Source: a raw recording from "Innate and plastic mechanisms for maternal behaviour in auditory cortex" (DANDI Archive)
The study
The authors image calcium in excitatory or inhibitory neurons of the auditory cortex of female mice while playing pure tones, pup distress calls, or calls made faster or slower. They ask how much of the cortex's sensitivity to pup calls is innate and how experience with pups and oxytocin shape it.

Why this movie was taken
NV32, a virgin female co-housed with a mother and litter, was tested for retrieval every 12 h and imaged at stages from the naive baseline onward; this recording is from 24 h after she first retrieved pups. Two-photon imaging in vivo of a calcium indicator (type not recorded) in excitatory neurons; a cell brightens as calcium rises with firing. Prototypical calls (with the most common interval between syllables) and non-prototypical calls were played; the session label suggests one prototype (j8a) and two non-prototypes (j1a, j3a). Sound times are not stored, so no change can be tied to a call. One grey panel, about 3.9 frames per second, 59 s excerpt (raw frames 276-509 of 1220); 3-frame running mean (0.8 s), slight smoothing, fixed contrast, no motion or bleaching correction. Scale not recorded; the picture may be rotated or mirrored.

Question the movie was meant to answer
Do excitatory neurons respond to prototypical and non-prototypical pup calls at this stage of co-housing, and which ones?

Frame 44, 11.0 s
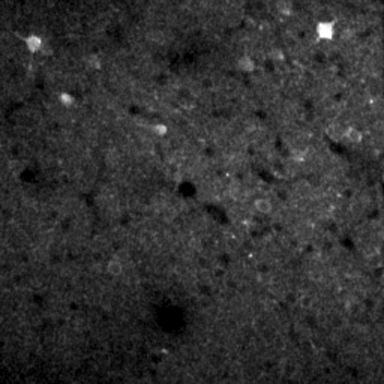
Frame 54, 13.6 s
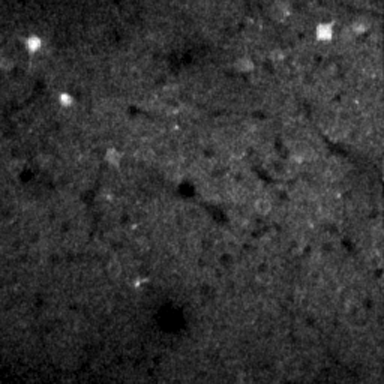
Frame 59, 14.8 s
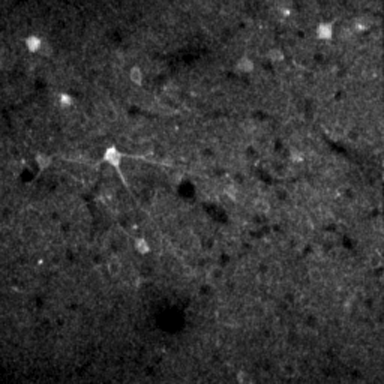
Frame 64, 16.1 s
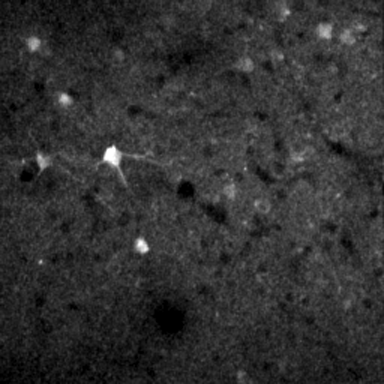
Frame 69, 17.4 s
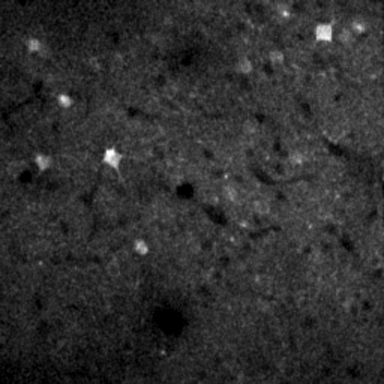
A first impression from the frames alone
Soma lights as a cytoplasmic ring at burst onset and fills in about a second or two later. Seen: the round upper-corner neuron looks mottled or ring-like with a darker centre at 11.0, 35.3 and 47.1 s, then evenly filled at 11.8, 37.1 and 48.9 s. The saturated cell is a ring at 48.9-49.2 s and filled by 50.7 s. Display clipping could hide a dark nucleus at the peak, but at 37.1 s the upper-corner soma is already dimmer than at 35.3 s and still looks filled. Known: nuclear calcium usually rises and falls more slowly than cytoplasmic calcium, and indicator inside the nucleus reports it. Inference: these cells may have some nuclear indicator, so their long tails may partly be nuclear calcium rather than prolonged firing. This would weaken the earlier reading of the ring at 48.7 s as evidence against overfilling.

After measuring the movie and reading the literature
Cell centres light later and fade slower
In 9 of 81 testable cells the centre of the cell body brightens or fades later than its edge, possibly because calcium sensor has leaked into the nucleus, and in one burst measured closely this made the whole-cell trace look longer than the edge did.

What cannot be tested comes first: there is no counterstain, z-stack or raw unaveraged frame, so the nucleus is inferred.

The first reader saw somata light as rings and then fill. Both named cells do this. The saturated cell is a ring at frames 192-194 and filled by 195-198, its centre reaching half-rise 0.34 s after its rim. The upper-corner cell is mottled rather than ringed, but its core/rim ratio drops at all three onsets and climbs through each decay. In its 35 s burst, with no core or rim pixel clipped, the rim falls to a quarter in 1.94 s and the centre in 4.15 s. The whole-soma trace takes 3.40 s, although its half-decay barely differs from the rim's. The longer tail is therefore shown for one burst of one cell.

A static relation does not explain the lag: a slowed copy of the rim predicts the centre better than a cubic curve, and the reverse never helps. Clipping mattered. With it loosely handled 15 of 87 cells passed; with clipped frames and the following 3 s removed, 9 of 81 pass, all also beating the cubic, and 0 of 81 in reverse. These lie in the main movie (2 of 16), 989 (3 of 20), 985 (3 of 15) and 941 (1 of 8). The two other recordings of this mouse have none (0 of 9 and 0 of 13).

Several results weaken the nuclear reading. A ring control and two compact cells show a smaller lag, so some of it may be a general radial gradient. Opposite halves of the rim pass the loose threshold in 5 of 87 cells. One event of a passing 985 cell has almost equal decays. Movement affects one 989 event, though background structure is within its usual range in the main movie and steady in 985.

Could processing have made it? The 3-frame mean and smoothing act alike on centre and rim; they blur the timing but cannot order it. Smoothing mixes the compartments and should reduce the difference. Contrast clipping can flatten the centre and did inflate the count. The 59 s excerpt limits bursts per cell.

Nuclear indicator remains the likeliest cause in the two named cells. The nearest opened paper already shows slower events in cortical cells with nuclear GCaMP; nuclear lag is also known in cultured neurons, while uncaging found no envelope delay. What is left is a within-soma example, useful as a caution: a ring at onset does not rule out nuclear indicator.

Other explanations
Radial gradient inside the cytoplasm, or thick centre and thin edge clearing at different speeds (15%). For: dendrites fade first, weaker lag in ring and compact cells. Against: round hole at onset, off-centre slow disc in the corner cell.
Axial or lateral motion (5%). Against: background structure correlation is within its usual range around the main onsets and steady in 985 f140-157. Against the control: opposite rim halves, best of four comparisons per cell, pass the original threshold in 5 of 87 cells, including the pyramidal cell at x112,y156 (0.43), and reach 0.37 in the corner cell. In 989 the correlation falls from 0.87 to 0.79 during one event, so motion is not excluded there.
Clipping or static non-linearity (3%). It did inflate the first count: 15 of 87 cells passed with clipping loosely handled, 9 of 81 with it strictly removed. It does not explain those 9.
Overlapping neuron (2%). Against: same order in all bursts of the corner cell.

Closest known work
PMC9699699 (opened), nearest: cortical neurons in vivo with GCaMP6m in the nucleus have wider, slower-on and slower-off events. Differs: compares cells, not centre and rim of one soma, in the passages read.
PMC9795003 (opened): Fura-2, cultured hippocampal neurons; nuclear flux peaks at 0.6 s, submembrane at 0.2 s. Differs: cultured, dye-loaded, electrically stimulated.
PMC1950097 (opened): uncaged calcium crosses the nuclear envelope with no measurable delay; contrary evidence.
PMC4177405 (opened): filled nuclei with viral GCaMP6, about 5% of cells excluded; no kinetics within a cell.
PMC6664352 (opened): no cell-nucleus passage found. PMC2262942 (opened): no match for nuclear.
Left as new: only the centre-versus-rim time course within single somata in these recordings.

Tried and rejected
Loose clipping rule: 15 of 87 forward; replaced by the strict rule, 9 of 81. Dropped by it: the pyramidal cell x112,y156 (0.27 strict), 989 x69,y257 (0.19) and 845 x111,y15 (just under threshold, irregular shape); three more were not testable. Opposite-halves control: 5 of 87 pass, so it is not a clean null. Core/rim ratio alone: baseline set by blurred mask edges. Decay half-times of the saturated cell: not measurable, it fires repeatedly. In its strict-free epoch around 49 s up to 8% of rim pixels clip. The words 'nucleus-sized' were withdrawn, since no scale is recorded.

